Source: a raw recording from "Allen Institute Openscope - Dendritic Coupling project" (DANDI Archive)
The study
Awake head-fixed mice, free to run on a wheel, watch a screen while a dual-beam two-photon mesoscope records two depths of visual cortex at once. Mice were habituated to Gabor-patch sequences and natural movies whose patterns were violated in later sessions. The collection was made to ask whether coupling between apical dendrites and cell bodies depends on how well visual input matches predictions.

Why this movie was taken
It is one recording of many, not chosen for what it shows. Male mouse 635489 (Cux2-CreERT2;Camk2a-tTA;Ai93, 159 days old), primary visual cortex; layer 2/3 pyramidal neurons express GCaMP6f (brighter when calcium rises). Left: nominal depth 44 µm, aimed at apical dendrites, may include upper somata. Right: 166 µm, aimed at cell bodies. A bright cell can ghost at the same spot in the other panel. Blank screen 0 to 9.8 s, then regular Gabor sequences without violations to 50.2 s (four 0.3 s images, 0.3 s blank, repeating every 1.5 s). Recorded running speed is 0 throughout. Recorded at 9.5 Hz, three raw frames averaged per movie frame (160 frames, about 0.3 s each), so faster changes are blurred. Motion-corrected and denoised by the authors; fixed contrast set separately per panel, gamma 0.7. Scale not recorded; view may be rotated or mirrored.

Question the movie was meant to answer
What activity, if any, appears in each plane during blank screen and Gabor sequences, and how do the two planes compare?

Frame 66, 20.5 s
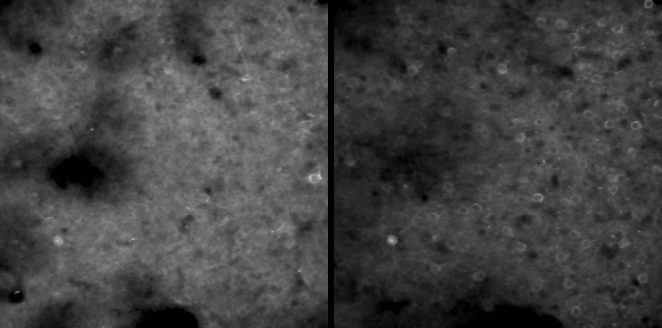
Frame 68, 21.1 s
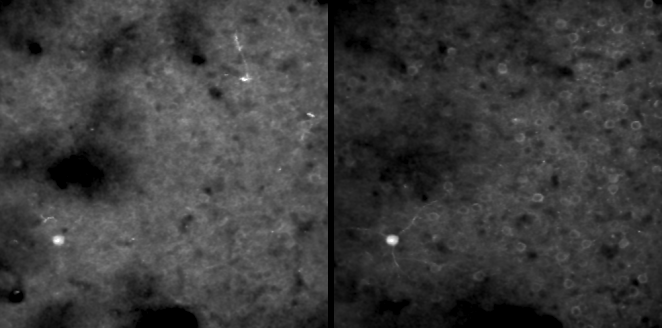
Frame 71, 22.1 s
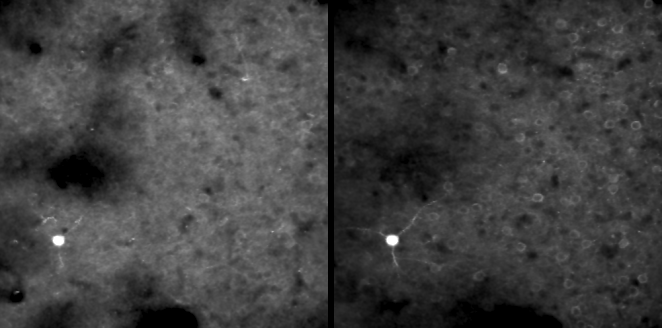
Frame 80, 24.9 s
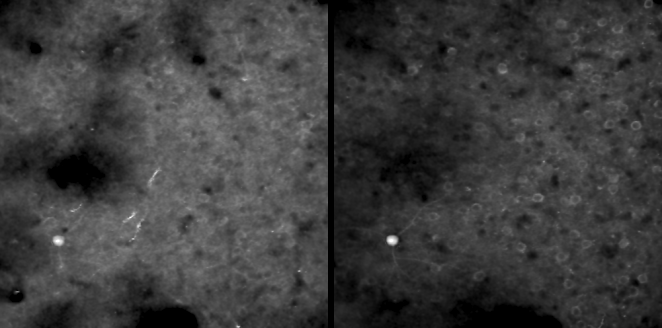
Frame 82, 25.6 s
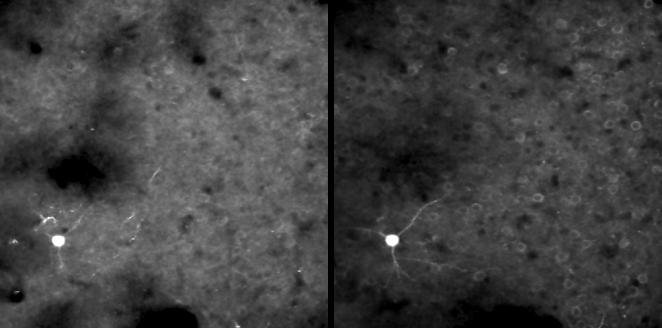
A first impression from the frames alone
Two shallow dendrite groups show partial events together, as the filled neuron begins its large burst. Seen: at 21.1 s the tree's node and main branch light without its side branches. A short edge process also lights, at the position of the brightest segment of the edge set active from 37.9 s, while the other edge segments stay dim. The filled neuron's burst begins in the same frame. The notes did not recognise this process as an early, partial edge event. Inference: common input may have recruited only parts of two arbors, or bursts too weak to invade them fully. Alternatively, the lone segment may belong to another cell whose dendrite overlaps.

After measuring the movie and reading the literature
Two dendrite groups light partly, once together
In mouse visual cortex, two separate groups of nerve-cell branches lit up only in part at the same moment, and the same two groups had one other partial event together in a movie taken 12 days earlier, though not clearly in the same branches.

What is missing comes first. No segment was traced and no cell body assigned; neither the raw frames nor the full sessions could be used. The cause is therefore untested, and a test for the same branches being spared on both days came out without support (tree rho 0.55, p=0.12; edge rho 0.40, p=0.6).

What is seen: at 21.1 s two groups of superficial dendrites brighten together in part. The tree's node and upper main branch and the edge segment E1 each rise by about 70 noise units; the branch between, E2 and E3 rise weakly; the left side branches, E4 and E5 do not. This is 1 of 4 tree events and 1 of 6 edge events; a smaller partial edge event at frames 83-84 came without the tree.

It is not just a dim copy. Against five frames of similar node brightness, the lower main branch carries 0.13 of the node signal where the others give 0.41-0.84. Against five frames of similar E1 brightness, E5 carries none where the others give 0.24-0.43. The evidence from thin side branches is weaker, since they are nearly as low on decay frames, and E4 is nearly dark in another event too.

The groups also coincide beyond chance: 3 of 4 tree events here, 2 of 3 in a movie of the same field 12 days earlier, combined p about 0.0001, and 0.002 without the two joint partial events. The test was chosen after looking; at zero-frame tolerance the main movie alone gives p=0.15. In the earlier movie, frame 92 is a second joint partial event: tip and detached spot are dark, but E3 and E5 light and the lower-branch gap is absent. A third movie of the field shows an E1-led event without the tree, and the other 3 mice gave no evident partial events.

Could processing make it? Averaging three frames blurs order within 0.3 s but cannot by itself darken E5. Denoising might suppress weak thin branches. A single plane hides connections and exaggerates gaps. Slow focus drift is possible: the static image changes gradually, and all full edge events come 16 s or more later. The 50 s excerpt limits every count.

The filled neuron's soma rises mainly one frame after the groups begin; its link is weaker.

My reading, at about 0.5, is weak simultaneous drive with incomplete calcium spread. Branch-dependent failure is known in layer 2/3 slices (PMC8979587), rare small branch events in layer 5, lasting ensembles of cell bodies. What remains new is small: two neighbouring groups, partial together, twice.

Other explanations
1. Uniformly dim event at fixed proportion: excluded by the lower branch, E2, E3 and E5. A nonlinear version, calcium or GCaMP rising steeply with spike number, survives inside the best explanation.
2. E1 belongs to another overlapping dendrite: about 0.2 for the edge half. For: E1/E2 ratio varies, E1 leads at 133 and in rec_15984110. Against: E2 and E3 rise at 68; E1 joins 5 of 5 full edge events. Untraced.
3. Local dendritic spikes: about 0.15. For: the branch between two bright sites is dim. Against: frame 92 lacks that gap; no soma trace.
4. Slow focus drift altering segment brightness between frame 68 and the comparison events: about 0.1. For: static-image correlation declines; E4 and E5 resting signal is higher after frame 121 (E5 0.023 to 0.044-0.060), and all full edge events come after frame 118, so every edge comparison crosses this interval. Against: no step at 68; the tree comparison at frame 93 is only 8 s later.
5. Fast lateral motion or deep-plane ghost: below 0.05.
6. Denoising suppressing weak thin branches: about 0.1 as a contributor. The method is not named in the record.
7. Chance: unlikely for tree with edge group; not excluded for the filled neuron (tree with its shallow process 2 of 4, p=0.013; earlier movie 1 of 3, p=0.23; edge with it 2 of 6, p=0.037, and 2 of 3, p=0.025).

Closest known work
Nearest: PMC8979587 (opened, passages). Layer 2/3 apical branches in slices: single back-propagating spikes evoke little calcium in some branches but plenty in sisters; bursts evoke some in most. Same: branch recruitment changes with event strength. Differs: slice, evoked, one cell at a time.
PMC6974354 (opened, passages): layer 5 tufts in awake V1; about 3% of events branch-specific, the smallest ones. Differs: layer, single cells.
PMC6821494 (opened, passages): motor cortex; most dendritic transients coincide with global events, with local modulation. Differs: area, single cells.
PMC8376248 (opened, passages): layer 2/3 V1 ensembles lasting up to 46 days. Differs: cell bodies, whole-cell activity.
PMC7001879 (opened, passages): many layer 1 tufts imaged together; notes that two putative trees may be one neuron or two synchronised ones. 
PMC10860604 (opened, passages): predecessor study.
Left as new: only the coincidence of partial events in two neighbouring dendrite groups, seen twice.

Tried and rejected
Fixed-proportion dim event: rejected. Fast lateral motion and deep ghost: rejected. Whole-field synchrony: only 4 active blocks in the shallow plane and 6 in the deep at frame 68, near the means of 2.8 and 3.5. Gabor phase: onsets from 0.36 to 1.23 s of the 1.5 s cycle, too few to judge. Four-system ensemble: significant by shifts but chosen after looking, and the fourth system is dark at frame 68; not claimed. Repeat of the same spared branches: tested, not supported. Partial events in other mice: not evident. My earlier use of E4 as the key spared segment is narrowed, since E4 is nearly dark at frame 159 too; E5 in the earlier movie was partly outside the registered field (22 of 45 pixels valid) and is now measured on those only.

